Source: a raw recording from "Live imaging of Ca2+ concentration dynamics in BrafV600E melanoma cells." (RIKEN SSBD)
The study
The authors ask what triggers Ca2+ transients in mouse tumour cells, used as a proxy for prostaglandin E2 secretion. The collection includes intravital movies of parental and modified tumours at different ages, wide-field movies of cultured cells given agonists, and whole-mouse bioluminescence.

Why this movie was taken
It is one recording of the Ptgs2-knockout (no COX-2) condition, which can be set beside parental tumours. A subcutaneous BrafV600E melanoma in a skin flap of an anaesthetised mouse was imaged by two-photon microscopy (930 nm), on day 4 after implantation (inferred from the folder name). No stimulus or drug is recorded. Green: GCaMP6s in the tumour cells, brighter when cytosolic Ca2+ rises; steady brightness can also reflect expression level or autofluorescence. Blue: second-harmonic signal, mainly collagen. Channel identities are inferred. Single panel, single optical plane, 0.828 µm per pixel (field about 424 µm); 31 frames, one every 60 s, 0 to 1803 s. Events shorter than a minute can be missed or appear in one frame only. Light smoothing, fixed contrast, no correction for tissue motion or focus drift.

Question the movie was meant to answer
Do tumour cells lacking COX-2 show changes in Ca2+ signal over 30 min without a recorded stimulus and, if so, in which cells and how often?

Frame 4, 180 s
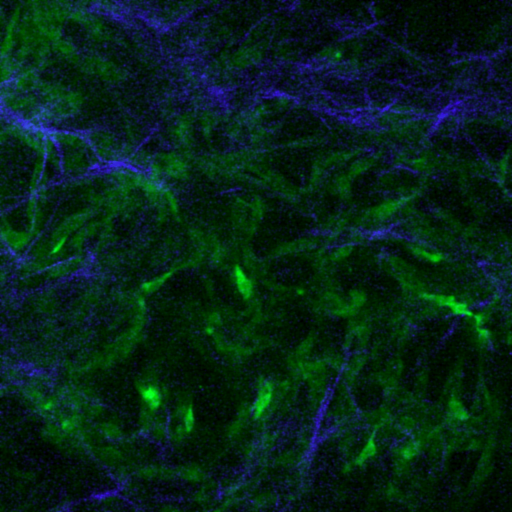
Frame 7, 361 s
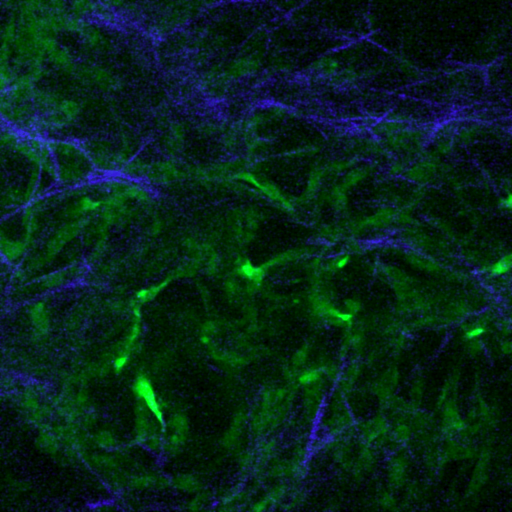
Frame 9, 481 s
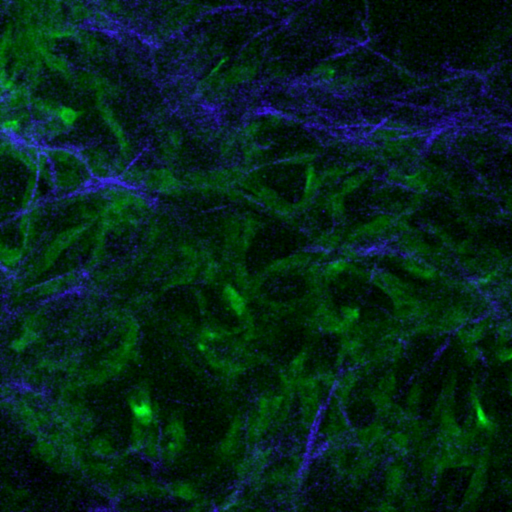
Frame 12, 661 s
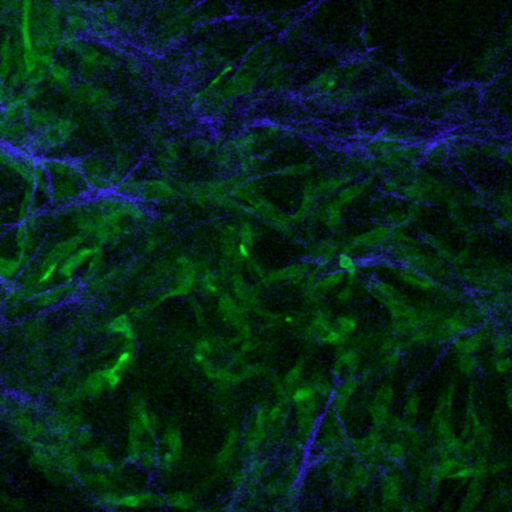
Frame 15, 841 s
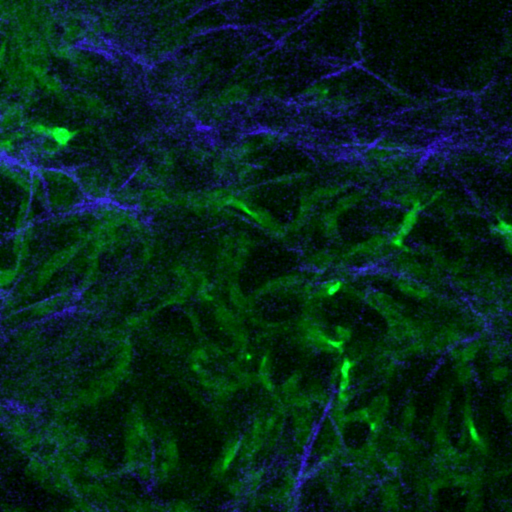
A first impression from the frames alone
Two apparently connected cells fall into step, then slip apart as if running on 5- and 6-minute clocks. Seen: the triangular cell fires at 120, 421, 781, 1082, 1382 and 1683 s; the branched cell at 180, 421, 781, 1142 and 1502 s. The branched cell's lag is therefore about 60, 0, 0, 60 and 120 s, and it has not joined by 1683 s. From 781 s on, one repeats every 300 s and the other every 360 s. The triangular cell's only 360 s interval (421 to 781 s) is the one spent in step with its neighbour. At 781 s a small extra bright body lies between them. Inference: weak, temporary coupling that synchronised two different intrinsic oscillators for one cycle, then lost hold. Independent oscillators passing through phase would look similar.

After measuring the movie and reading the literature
Two neighbouring tumour cells coincide twice, probably by chance
Two melanoma cells whose processes seem to meet each flash with calcium about every five to six minutes, but their two shared flashes are no more than chance would give.

Coupling between these two cells cannot be tested directly here: contact in depth, junction block and sub-minute order are unavailable. What can be tested, whether they coincide more than chance, came out against the claim.

In this COX-2-null melanoma many cells brighten briefly and repeatedly without a recorded stimulus. The first reader picked two whose processes seem to meet, and proposed that one set the other's timing and then lost hold. The firing is real: 11 of 11 listed peaks are present after drift correction, at 4-8 times baseline. The cells share 2 of the branched cell's 5 events.

The connection is weaker than described. The processes appear continuous in one of the two shared frames. In the other, the middle part is dark. In frame 13 an arc from the left lights the same middle part while the triangular cell is quiet, so another cell's process appears to overlie it. One smoothed plane can merge overlying processes.

Coincidence is what chance gives. Sliding one train past the other yields two or more shared frames in 26% of shifts, and equally close lags in 26%; simulated independent clocks give about 30%. Two consecutive shared cycles are rarer, 3 of 31 shifts. Across 171 pairs, 34 share two or more frames against 29 expected (range 20-39), regardless of distance. The branched cell shares four events with a rod-shaped cell about 107 um away, more than with its supposed partner.

The 5- and 6-minute clocks are uncertain. One unvarying clock of 301-320 s fits every triangular-cell time, including the 360 s interval said to mark entrainment, but only if a flash is detectable for at least 48 s; at 36-45 s none fits. Parental films taken every 6 s show many transients of 36-54 s at 40% of peak, so missed events or jitter remain possible. In those films eight cells repeat at 246-426 s, one repeats faster, and a cell with true intervals of 306 and 318 s can show 5- and 6-frame intervals, or lose events, when resampled each minute. The two mean intervals do not differ detectably.

One feature remains unexplained. The branched cell's first interval is 240 s, then three of 360 s; no strict clock fits. A single advance through contact could do this. So could ordinary irregularity: five of nine other repeat-firing cells were more irregular.

The likely source paper could not be read. The nearest paper opened, PMC10945702, cites frequent calcium transients in melanoma; nothing new is established here. I infer independent, slowly recurring cells, about 80% likely. Imaging every few seconds in a small volume, with the process cut, would decide it.

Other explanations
Transient weak coupling through the processes: about 10%. For: processes appear to meet and both cells fire in frame 8; the branched cell's 240 s interval ends there. Against: no excess over chance, no distance dependence, continuity in 1 of 2 coincident frames.

Missed firings: contributory. Subsampling parental traces at 60 s often drops events: for the cell with three events, only 2 of 7 distinct resampled patterns keep all three. The 5- and 6-minute figures may therefore be upper estimates. Fast aliasing is unlikely: the only triangular-cell aliases found (periods of about 33 and 50 s) need events of about 6-10 s, shorter than the clean transients, and none fits the branched cell.

Common input or tissue motion driving both: under 5%. Bright frames are confined to cells, and neighbours fire in other frames.

A third cell's process forming part of the apparent bridge: plausible from frame 13; compatible with any of the above.

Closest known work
Nearest opened: PMC10945702 (passages). It cites frequent calcium transients in melanoma tissue; same phenomenon, but no pair timing in the passages read.
PMC4063716 (passages opened): laryngeal carcinoma cells joined by tunnelling tubes, some with connexin-43 gap junctions, which the abstract presents as routes for electrical synchronisation; same proposed link, but in culture and not calcium clocks in vivo.
PMC10847113 (passages opened): glioblastoma tumour-microtube networks with calcium recording; it cites Hausmann et al. 2023 on autonomous rhythmic activity in glioma networks (not read). Same kind: calcium activity in process-linked tumour cells; differs in tumour and in network-level evidence.
PMC10803032 (abstract only): beta-cell intrinsic dynamics rather than gap-junction structure dictate functional-network subpopulations; a caution against reading coincidence as connection.
Left as new: nothing established. The untested remainder is one possible phase advance in one cell.

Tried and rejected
Tests run: registration and drift check; ROI traces; plane similarity, frames 1-8 match less well than later ones; strict-clock and alias fits; Monte Carlo of independent clocks; circular shifts and all-pairs null with distance; nearest-lag and run statistics, parental pair onsets, same detector on day 1 and day 14.
Tests that cannot be run here: process contact in depth, coupling block, and order of firing within a minute.
Rejected: first duration estimate from noisy automatic regions, and a check because it still held one-frame events; clean-cell ROIs were used. The likelihood grid in a check was too sparse to rank models for the branched cell. Branched-rod 2:1 locking was rejected as a finding: P = 0.03 in one of 171 pairs is expected by chance.
Could processing have produced it? The 5/6-frame intervals can be made by 60 s sampling. Smoothing and single-plane imaging can merge overlying processes into an apparent bridge. Neither makes the bright cells themselves; display saturation clips peak heights, not firing frames.
Limits: event lists are partly automatic with a few manual corrections, and the all-pairs statistics inherit that.

